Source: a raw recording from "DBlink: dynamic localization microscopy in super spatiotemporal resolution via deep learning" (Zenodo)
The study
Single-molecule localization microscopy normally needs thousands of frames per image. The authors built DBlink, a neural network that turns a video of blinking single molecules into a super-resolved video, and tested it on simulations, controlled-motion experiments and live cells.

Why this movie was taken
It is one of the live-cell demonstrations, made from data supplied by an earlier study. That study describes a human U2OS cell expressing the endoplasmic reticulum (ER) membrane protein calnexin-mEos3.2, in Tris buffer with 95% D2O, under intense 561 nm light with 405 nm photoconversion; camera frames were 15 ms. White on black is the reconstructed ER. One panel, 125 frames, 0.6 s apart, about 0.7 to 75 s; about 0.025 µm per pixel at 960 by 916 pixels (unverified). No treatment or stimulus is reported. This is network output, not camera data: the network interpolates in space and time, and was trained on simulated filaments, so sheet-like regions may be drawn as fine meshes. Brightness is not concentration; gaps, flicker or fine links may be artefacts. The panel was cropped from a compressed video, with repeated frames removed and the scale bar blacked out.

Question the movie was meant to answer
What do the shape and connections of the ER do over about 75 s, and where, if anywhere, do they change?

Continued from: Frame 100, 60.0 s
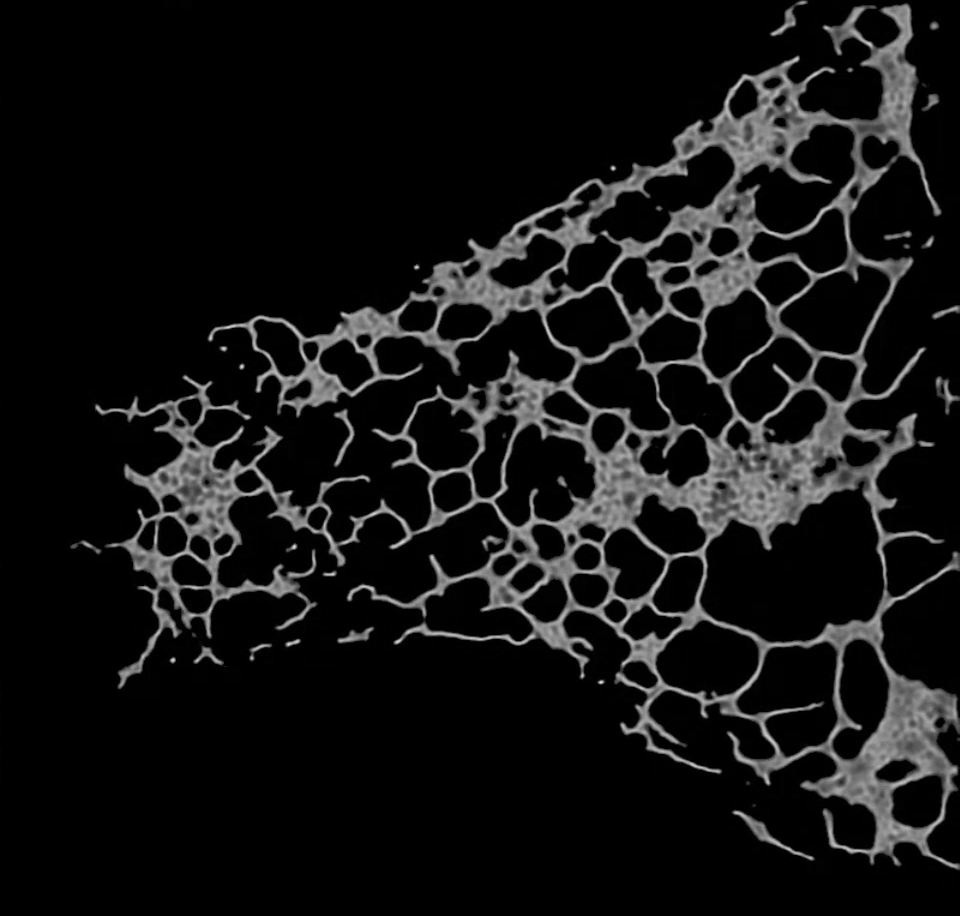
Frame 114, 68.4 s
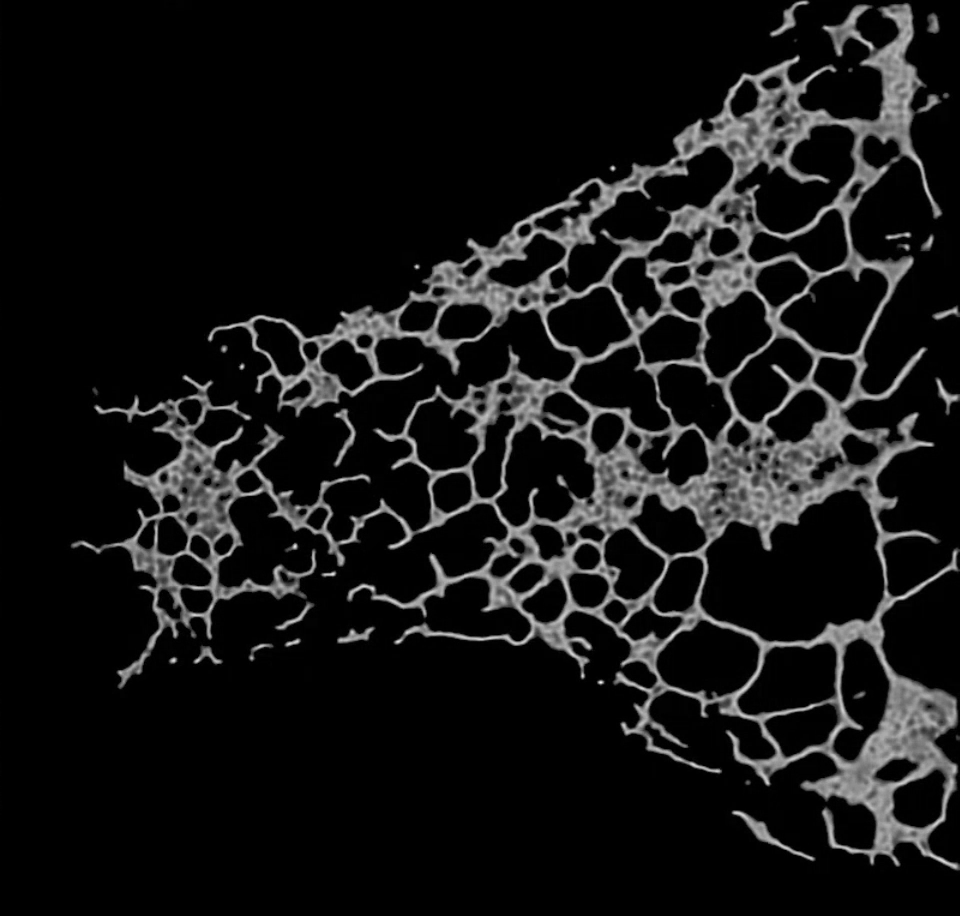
The ER's growing side branch in the wide end now appears to complete its crossing, and the gap closes from both sides. The branch tip stands still from about 59 to 65 s, some 0.3 µm short, while the tubule opposite puts out a small bump facing it from about 62 s. At 66.0 s a thin strand bridges the two, and by 68.4 s it has thickened and divides the polygon in two. Two ER membranes brought this close could be tethered and fused by atlastin, so this is a good candidate for a new three-way junction. The bump may be the opposite wall being drawn toward the tip, or both may be parts of a tubule only now sampled. Touching without fusion, or network bridging of a small gap, would look the same, so the junction's persistence is the test.

The surrounding junctions barely shift. A tiny hooked spur appears in a large polygon on the flank side of the main sheet from about 65 s and stays, while a detached fleck appears beside the wide-end sheet; the first may be a nascent tubule, the second is probably sparse signal. The sheets keep their outlines as their mesh sharpens together across the cell, which favours reconstruction texture over simultaneous fenestration.

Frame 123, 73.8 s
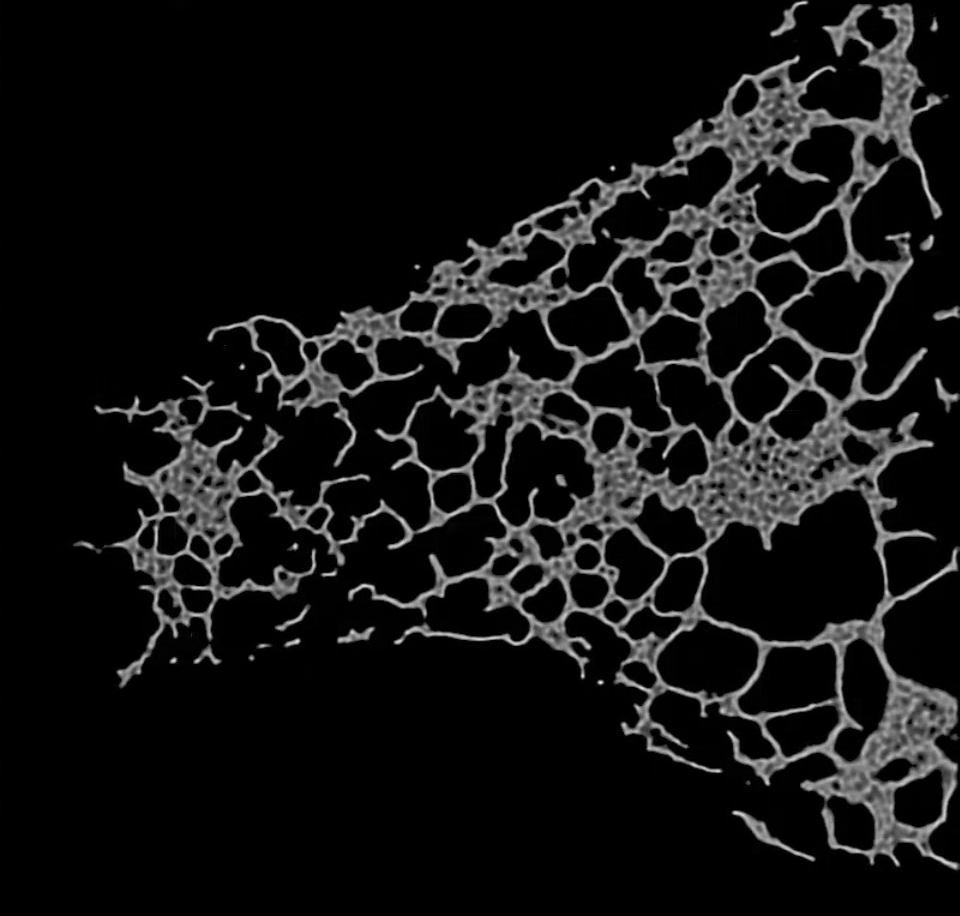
The ER ends the interval much as it began, and its main result is that the new crossing tubule in the wide end holds. Its contact with the opposite wall has now lasted about 8 s without recoiling. That is what a fused three-way junction would do, so fusion is somewhat more likely, although a tethered, unfused tip or a bridged gap remains possible.

Smaller changes are less secure. Beside the main sheet, a projecting stalk fades and leaves the blob at its tip isolated, as that blob had been for the first half minute. The loose tip left when the neck beside the flank band parted is likewise cut off from its root. Tubules may have retracted there, but ER does not normally fragment at rest, and missed membrane is likelier. Near the narrow end, a detached strand now joins its neighbouring network, probably recovered signal. The fleck beside the wide-end sheet fades out, as expected of sparse calnexin signal, and the tiny hooked spur I called a possible nascent tubule is no longer distinct.

The sheets' mesh becomes more uniform across the cell inside nearly fixed outlines, which again favours reconstruction texture. Over the movie, resting remodelling is local, within a persistent network.

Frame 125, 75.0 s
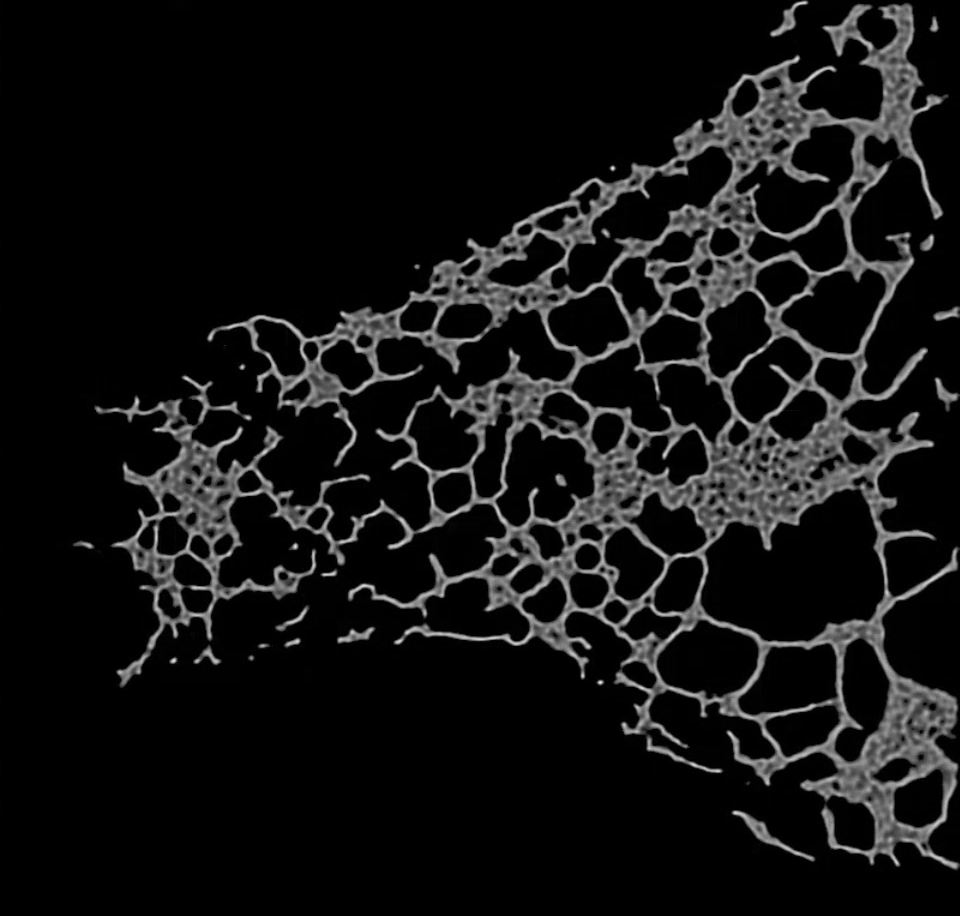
The ER ends as a standing network: over these last 1.2 s its junctions, polygons and sheet outlines stay put, and the new crossing tubule in the wide end still meets, or nearly meets, the opposite wall. The tubule has not recoiled, which adds slightly to the case for a fused three-way junction, but so short an extension cannot settle it.

Only faint strands change. A thin tubule between two polygons on the flank side of the main sheet, continuous at 73.8 s, shows a short gap by 75.0 s, and the fine strand reaching out from the narrow end separates from its network. Neither side clearly retracts, as a severed tubule under tension would be expected to, so missed calnexin-mEos3.2 is likelier than breakage.

Across the movie, the best-supported remodelling is the few connections that formed and then held, including the crossing tubule and the longer of the facing pair, together with the collapse of one small polygon and the relocated junction between the ring and triangular polygon. All are local and occur without an applied stimulus.

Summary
The ER is one membrane compartment. From other work, curvature proteins shape its tubules, atlastin fuses tips into three-way junctions, and motors or microtubule tips pull tubules out against membrane tension. In this resting U2OS cell, calnexin-mEos3.2 shows a network of tubules, polygons and sheet-like patches whose main layout persists from 0.7 to 75 s.

Change was local, with connections both gained and lost. Several free-ended tubules met a neighbour and stayed joined to the end: the longer of the facing pair beside the main sheet (contact at about 14-15 s, solid by 24 s), a strand across a flank-side polygon (about 36 s), a spur on the flank side of the facing pair (about 41 s) and a tubule against the flank band (about 43 s, firm by 50 s). In the wide end, a stub present by 24.7 s grew into a side branch, mostly in steps near 30 and 48 s, stood still from 59 to 65 s, and was joined to a bump on the opposite tubule at 66.0 s. A small polygon beyond the large void closed at about 28 s, shrank, opened at 37-38 s and collapsed into a band by 43.8 s. Beside the main sheet, a tubule between two polygons came loose at 42-43 s and reattached about half a micrometre away by 46 s, as sheet filled much of one of them. Two links near the flank band parted at about 52 and 56-57 s. Many other strands came and went, probably through sparse sampling.

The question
The movie answers partly. The ER keeps its shape and most connections over 75 s: the frames at 0.7, 15.1, 43.8, 60.0 and 75.0 s show the same major polygons and sheets. The clearest changes are the small polygon beyond the void (closed at 34.3 s, gone at 43.8 s), the moved wall beside the main sheet (34.3 versus 53.4 s) and the new crossing tubule (absent at 15.1 s, free-ended at 43.8 and 60.0 s, joined or nearly joined at 75.0 s). The margins also change, but broken strands there are hard to separate from recovered signal. Fusion, breakage and sheet holes remain unproven, because the network interpolates in space and time and may draw sheets as mesh. The mesh sharpens gradually toward the end in both the main and the narrow-end sheet, which suits texture better than holes. Fast fluctuations could also be smoothed away.

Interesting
1. The crossing tubule spans roughly 1.7 µm in about 37 s (scale unverified), in two steps of about 0.3 µm with slow creep of about 0.03 µm/s between them, then a stop. In other cultured cells, tubule lengths are fairly constant over 10 s apart from a few rapid extensions (PMC8355327), and most extension is sliding along existing microtubules, with microtubule-tip attachment a small share (PMC7090928). Intermittent pulling is therefore possible, but stepwise recovery of a poorly sampled tubule could look similar. I am moderately sure of the growth, not the driver. Imaging microtubules, EB1 and late endosomes together, with nocodazole, would test this.

2. Some free-ended tubules persist throughout, including the shorter of the original facing pair near the main sheet. Their tips may be anchored, perhaps to microtubules or an organelle, because tension should otherwise retract them. Confidence is low to moderate, since a missed continuation would look identical. A second, densely labelled luminal marker and laser cutting at the tip would test it.

3. The outer patch in the wide end consolidates from broken strands at 0.7 s to a broad, sheet-like area by 43.8 s. Tubules may be merging into a sheet or dense matrix, but better sampling is equally likely. Raw localization counts and live STED or electron microscopy would distinguish these.

